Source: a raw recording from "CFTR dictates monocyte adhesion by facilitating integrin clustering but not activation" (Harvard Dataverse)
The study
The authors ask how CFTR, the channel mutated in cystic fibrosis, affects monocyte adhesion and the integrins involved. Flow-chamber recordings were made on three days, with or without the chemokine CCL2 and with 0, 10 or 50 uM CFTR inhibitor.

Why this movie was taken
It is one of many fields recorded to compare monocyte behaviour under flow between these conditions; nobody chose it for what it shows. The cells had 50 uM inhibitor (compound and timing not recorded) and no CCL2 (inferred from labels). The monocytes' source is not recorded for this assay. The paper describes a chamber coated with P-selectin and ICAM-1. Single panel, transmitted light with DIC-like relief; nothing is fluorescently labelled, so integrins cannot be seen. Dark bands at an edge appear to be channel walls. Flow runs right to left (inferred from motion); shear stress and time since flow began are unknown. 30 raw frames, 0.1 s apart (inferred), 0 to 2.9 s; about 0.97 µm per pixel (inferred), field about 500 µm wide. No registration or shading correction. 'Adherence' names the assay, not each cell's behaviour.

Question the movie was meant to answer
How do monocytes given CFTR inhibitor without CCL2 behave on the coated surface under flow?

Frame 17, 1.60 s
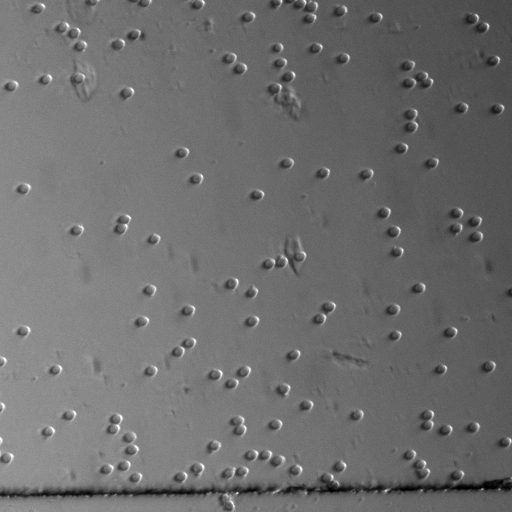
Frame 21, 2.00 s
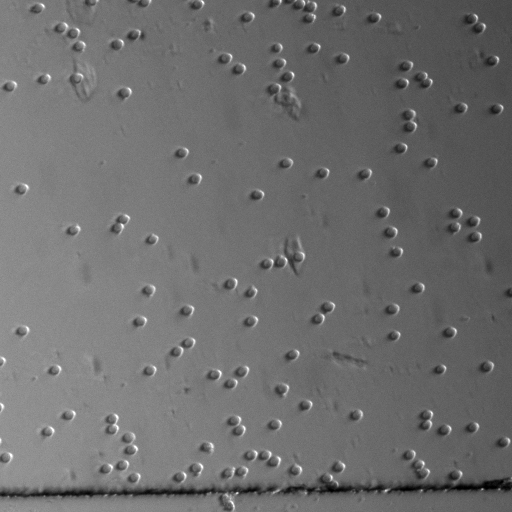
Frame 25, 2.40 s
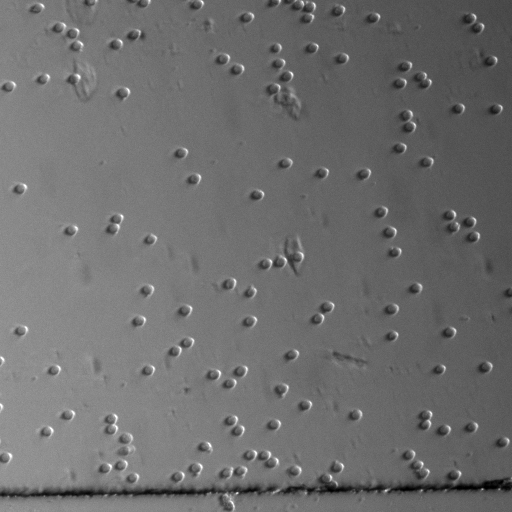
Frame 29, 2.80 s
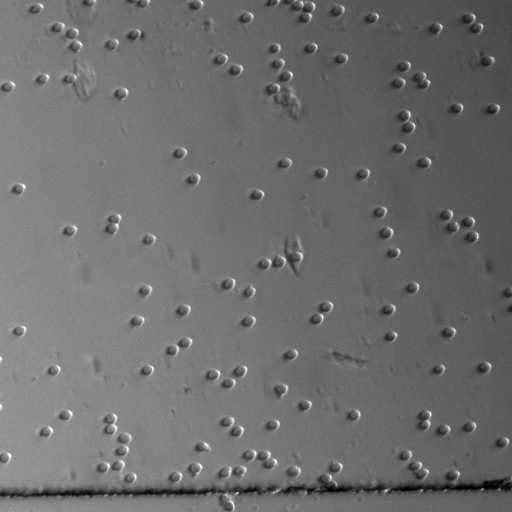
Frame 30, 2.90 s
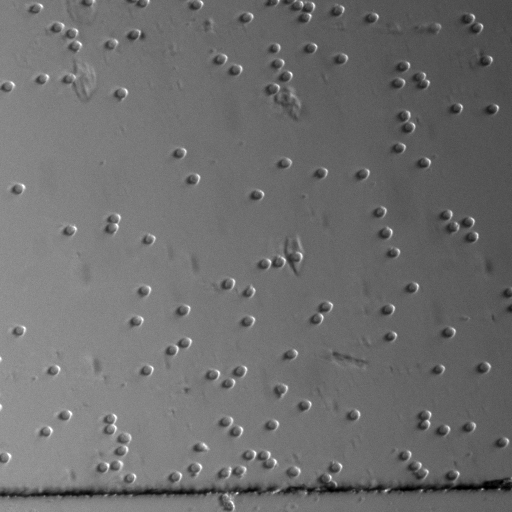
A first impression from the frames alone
A monocyte from the stream brakes as it passes a pair, holds briefly and leaves. Seen: the incoming streak broadens just past the pair at 2.6 s, a crisp cell is present at 2.7-2.8 s, and it fades into a faint downstream streak by 2.9 s. Inference: grazing the bound pair removed enough speed for a few floor bonds to form, but they failed after about 0.2 s. It is the only capture attempt seen, and it links possible cell-assisted braking to a short tether lifetime.

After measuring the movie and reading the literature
A passing monocyte slows behind two settled cells
In one case, a white blood cell carried by the flow slowed as it passed two settled cells, then held to the surface about 40 µm further on for roughly a quarter of a second and was slipping again when the recording ended; whether the settled cells caused the hold could not be tested.

Untested first: whether settled cells raise the chance of capture cannot be answered here. There is 1 arrival from the stream in this movie and none detected in 5 others, so captures beside and away from bound cells cannot be compared, and contact cannot be seen in a top view.

What is seen is real. A monocyte enters from the right, passes a pair of settled monocytes and appears sharp about 39 µm beyond the lower one. One 0.1 s exposure records the slowing: the streak is about twice as dense behind the pair as before it, well above anything in 16 earlier frames at the same place. It is densest immediately behind the pair. The path runs 4-6 px from the lower cell's centre line, then shifts in behind it.

Several measurements weigh against a causal story. After its slowest point the cell seems to speed up again and may be back near its upstream speed before the hold site, although the end of the exposure accounts for part of that. The pair does not recoil. In this crowded field 91% of positions lie within 45 px of a settled cell and 20% directly in the lee of one. Two other measurable streaks passed settled cells without clear slowing, though these were faster and probably higher.

The cell then holds for roughly 0.2-0.25 s. In the last frame it smears only about 15-18 px downstream. It was slipping near the floor when the file ended; departure is not shown, and a similar 14-px slip by another cell ended in a new hold.

Projection and averaging matter. Overlap with the pair could be passage overhead. Speed is read from blur within one exposure, and a change in height or focus would also alter streak density. The three-second excerpt cuts off the ending and hides what other arrivals do. None of these could create the cell's appearance or its hold over two frames.

I put 70% on the pair contributing to the momentary slowing, but only 35% on that slowing helping to cause the hold; ordinary capture by the coated floor is somewhat likelier. Floor bonds are inferred, their type unknown. Nothing bears on CFTR.

The record does not mention this and the paper could not be opened. The nearest work opened, PMC3281875, describes tumour cells tending to be captured on the downstream side of adherent neutrophils. Left as new is one monocyte example at a longer distance, of unproved cause.

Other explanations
1. The hold was ordinary primary capture by the coated floor, unrelated to the pair: about 55%. For: apparent re-acceleration before the hold; 20% of the field lies 10-45 px directly downstream of a settled cell, 91% within 45 px of one, and 74% of random landing points have a same-row upstream cell. Against: slowing and path shift sit at the pair.

2. Slowing by flow disturbance alone, with no contact: cannot be separated from contact in this view; within the 70% above. For: no recoil, and apparent re-acceleration after the pair fits a local disturbance. Against: it does not by itself explain a stop of 0.2 s or more.

3. The slowing itself was a first floor bond that happened to form behind the pair: about 25%. For: lowest speed at that point. Against: coincidence with the pair.

4. Long cell-cell tether holding the cell 39 µm away: under 5%; none visible.

5. Artefact of repeated frames, drift or focus: under 1%; frame differences and brightness are steady and neighbours creep normally.

6. CFTR inhibitor effect: cannot tell.

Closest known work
Nearest opened: PMC3281875 (passages). It states that moving tumour cells tend to be captured on the downstream side of an adherent neutrophil, and treats approach, collision, transient aggregate, adhesion and detachment, with reduced drag in aggregates. Same: a flowing cell meets a bound cell and slows or stops downstream. Differs: tumour cell and neutrophil, close contact, not a monocyte stopping 39 µm on a floor described as P-selectin/ICAM-1. What is left as new: only one monocyte example at a longer distance, cause untested.

PMC4569560 (passages): simulation in which a tumour cell with repulsion moves over and past a bound neutrophil; model only.

PMC8230032 (passages): review; sharp slowing after first wall contact, jumps when tethers break; cites Kunkel 1998 on primary and secondary capture in vivo, which was not opened.

PMC4928115 (abstract only): forward microjump when a single neutrophil tether breaks, like the final slip.

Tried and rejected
Run on review: dwell in 6-px windows with frames 10-25 as null, and speed across settled cells for other streaks. Of 3 isolated passes, 2 had a usable signal and 0 of 2 showed a clear slowing (0.0025 to 0.0032; 0.0028 to 0.0018). These cells moved two to three times faster than the event cell did upstream, probably higher up, and their signals are near the noise ceiling, so they are not a matched control.

Discarded: the first unmixing, whose windows overlapped the pair and gave sums above 1. The movie-wide streak count: the vertical control gave more hits than the horizontal in three of six movies at threshold 4.5, and 7 against 13 in the main movie at 5.5, so no capture rate per passage is claimed. My first dwell estimates gave 0.0057-0.0083 and 0.0098-0.0204 and agree with a check.

